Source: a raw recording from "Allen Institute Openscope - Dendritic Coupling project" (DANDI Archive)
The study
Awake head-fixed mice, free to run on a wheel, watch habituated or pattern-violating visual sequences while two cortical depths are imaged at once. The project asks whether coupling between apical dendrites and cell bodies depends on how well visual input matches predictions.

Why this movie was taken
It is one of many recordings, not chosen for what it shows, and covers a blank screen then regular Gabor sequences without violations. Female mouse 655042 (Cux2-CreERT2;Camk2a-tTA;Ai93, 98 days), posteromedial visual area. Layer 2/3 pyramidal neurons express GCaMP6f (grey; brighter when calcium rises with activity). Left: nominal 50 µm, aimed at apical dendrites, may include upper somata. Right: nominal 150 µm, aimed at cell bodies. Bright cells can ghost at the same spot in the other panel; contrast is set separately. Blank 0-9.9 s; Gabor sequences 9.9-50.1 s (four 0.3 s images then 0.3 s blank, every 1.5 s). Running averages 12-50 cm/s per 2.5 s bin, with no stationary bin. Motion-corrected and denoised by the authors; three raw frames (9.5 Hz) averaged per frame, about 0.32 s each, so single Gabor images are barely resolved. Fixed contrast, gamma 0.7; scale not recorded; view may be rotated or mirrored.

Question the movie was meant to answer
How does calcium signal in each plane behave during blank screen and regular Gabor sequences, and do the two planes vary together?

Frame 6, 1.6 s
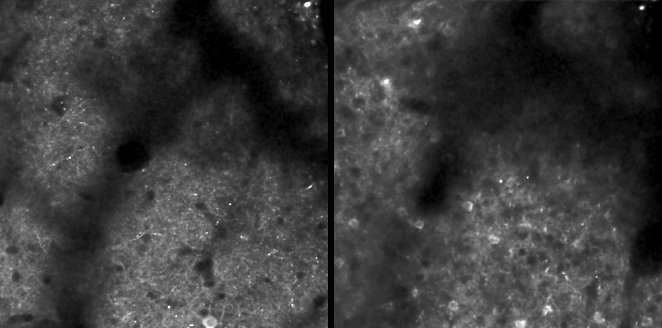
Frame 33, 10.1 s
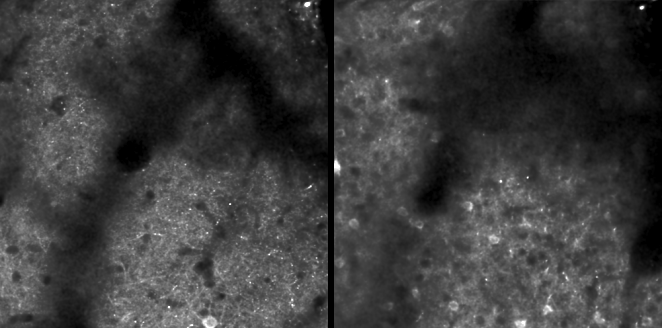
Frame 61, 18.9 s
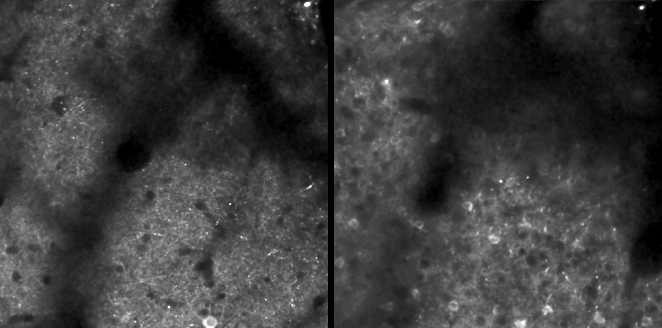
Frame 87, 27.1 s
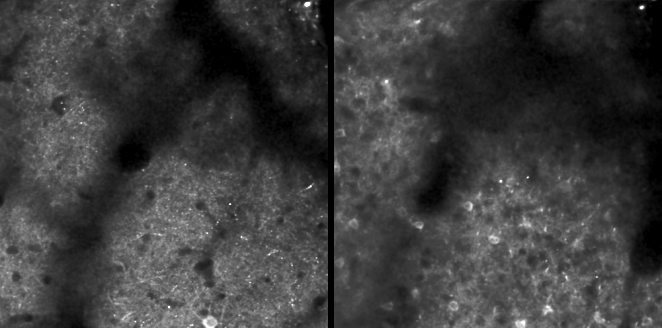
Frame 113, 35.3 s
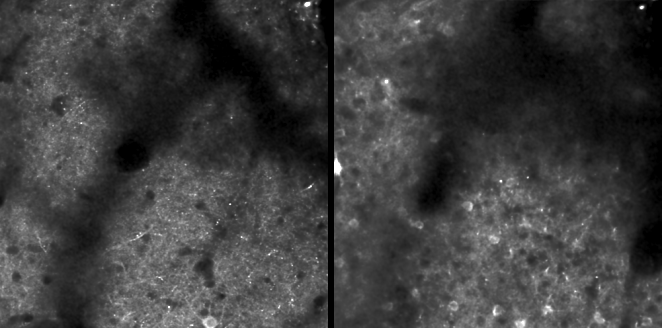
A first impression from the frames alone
Rare, all-branch dendritic events that start late in, not at the start of, a neighbouring cell's bout. Seen: the same segments and the deeper spot light together only twice, at about 2.8-5 s and 32.2-35 s. In the first event the upper cell was already strongly active from 1.9 s, and the dendrites rose only at its renewed flare at 2.8 s. In the second, a slight rise at 32.2 s came with a group of deeper somata and the strong rise came at 32.8 s, when the lower-patch neuron joined. Short single flares of the upper cell at 11, 18, 24, 26, 28 and 48 s, and its long bout from 36.6 to 42 s, drew in no dendrites. Inference: the tuft may need recruitment of several cells, or a build-up of local drive over about 0.5-1 s, rather than firing of that one cell. Two events cannot separate this from chance.

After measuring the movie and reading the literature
Rare whole-tuft calcium events with small precursors
In a running mouse, the visible branches of what looks like one neuron's upper dendrite lit up together strongly only twice in 50 seconds, both times after a much smaller brightening 0.6-0.9 s earlier that coincided with the start of a burst in a distant cell; two events cannot show a link between the cells.

The first reader's timing claim fails in both events. The tuft does not wait: it takes a small step in the same frame as the upper cell's bout begins, and rises strongly 0.6-0.9 s later. In event 1 the step is 0.10-0.27 dF/F at 1.9-2.2 s, unmatched in 400 displaced control regions per structure; event 2 repeats it at 32.2 s.

The rest of the observation stands. Two spiny segments, a spot, a lower-border segment, a trunk-like patch and a small deep spot, six of six structures, share a time course and are strongly bright only twice in 50 s, from 2.8 s and 32.8 s. Nine of eleven bout onsets of the upper cell drew no tuft rise.

The biology is probably ordinary. Under the point where the branches converge, a diffuse glow rises in the deep plane in both events, well above its quiet fluctuations. I infer that the soma is near or beyond this border; it was not seen. One neuron firing a few spikes and then a burst would light its branches together in two steps. The nearest paper I opened, on layer 5 tufts (PMC6974354), reports mostly global events, rarer in tuft than soma. What is left as new is only the small first step and its timing.

The need for several cells is not supported: two tracked cells were co-active at event 1, three or more at several times without any tuft event, and the correlation with co-active count is no better than shifted traces (p=0.14). Some measurements favour a link. Deep-cell onsets preceded the two tuft onsets more than in shifts (p=0.037), and both first steps match the upper cell's onset frames (p=0.006). But this match was noticed afterwards, weakens to p=0.019 when any of 11 cells may match and to 0.11 with one frame of tolerance.

A tuft-first origin is weakly suggested by event 1 and not by event 2: with clipped pixels removed, the step is 6-9% of peak in branches against 2-3% in trunk and deep spot, then 8-15% against 6-10%, and trunk and deep spot had already crept up before event 2. No such step was flagged in 40 events elsewhere, where injected steps were recovered in only 10-19. Correlated multi-branch clusters occurred in three of five other movies.

Display clipping affects peaks, not the quiet or first-step frames of the tuft. Denoising across frames and three-frame averaging could change the size or timing of the first step, and raw data were not available; they could not make the two large events. Cause, soma and mechanism remain untested.

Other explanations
(1) Several cells must be recruited (first reader): about 5%. For: up to 4 tracked cells co-active at frames 103-105; lower-patch cell onset at 105 in event 2; deep onsets before tuft onsets p=0.037 (n=2). Against: only 2 co-active at event 1; 3 or more at frames 36, 84, 89, 122-123 and 154 without tuft; tuft versus co-active count r=0.11, p=0.14.
(2) Local drive builds up over 0.5-1 s: about 15%. For: first step in 2 of 2 events, creep before event 2. Against: few spikes then a burst looks the same; the upper cell's long bout (frames 117-134) drew nothing.
(3) Input or state shared with the upper cell at bout onset: about 20%, compatible with the best explanation. For: exact match of 2 of 2 first steps, shift p=0.006 for this cell. Against: 9 of 11 onsets without tuft; post hoc; allowing any of 11 cells p=0.019, and with one frame tolerance p=0.11; tuft main rises in the cell's active frames p=0.075.
(4) Artefact: under 3% for the large events (local ring subtraction, displaced controls, branch-shaped signal in one plane only, no near-identical frames). About 10% for the size or timing of the first step: author denoising across frames was not testable on raw data and 3-frame averaging could merge steps; averaging alone could not make a step 2-3 frames early, and the dips at frames 9 and 104 argue against smear.
(5) Visual response: event 1 in blank, event 2 in Gabor block, so no common stimulus.

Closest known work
Nearest: PMC6974354 (opened, passages). Same: awake mouse V1 tuft signals dominated by widespread correlated events, branch-specific ones rare and small, tuft events rarer than somatic ones, coupling unaffected by vision or locomotion. Differs: layer 5, V1, same cell traced. Left as new: only the small first step in 2 of 2 events in one layer 2/3 PM tuft and its timing to a distant cell, neither established.
PMC7001879 (opened, passages): layer 1 tufts including Cux2 layer 2/3; extended events (described for layer 5) attributed to global spikes or backpropagation; barrel cortex, reward task.
PMC13612898 (opened, passages): layer 5 premotor tuft spikes accompanied by multiphasic synaptic input over hundreds of ms, most synchronized for population-coupled synapses; closest to rivals 1-3, but measures glutamate input, other cell type and area.
PMC10860604 (opened, passages): sister OpenScope study; cites mixed evidence on layer 2/3 coupling.
PMC10192216 (not opened, abstract only): its data descriptor.

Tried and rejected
Co-active count against tuft: r=0.11, p=0.14; whole-trace tuft against upper cell: r=0.21, p=0.09. First step against any of 11 cells: p=0.019 exact, 0.11 with one frame tolerance. Branch-first step: holds in 1 of 2 events after removing clipped pixels, and the segment ratios fell (event 2: 17-23% to 13-15%). First step elsewhere: 0 of 40, injection recovery 10-19 of 40. Shallow-plane glow at (75,318): too noisy. Faint shallow dendrite at y about 150: different time course, active in frames 1-30, so not included. Re-finding the tuft in rec_15984706: field registers (r 0.84-0.88) but other branches were active. Not possible: full-session 9.5 Hz, raw undenoised data, structural stack.

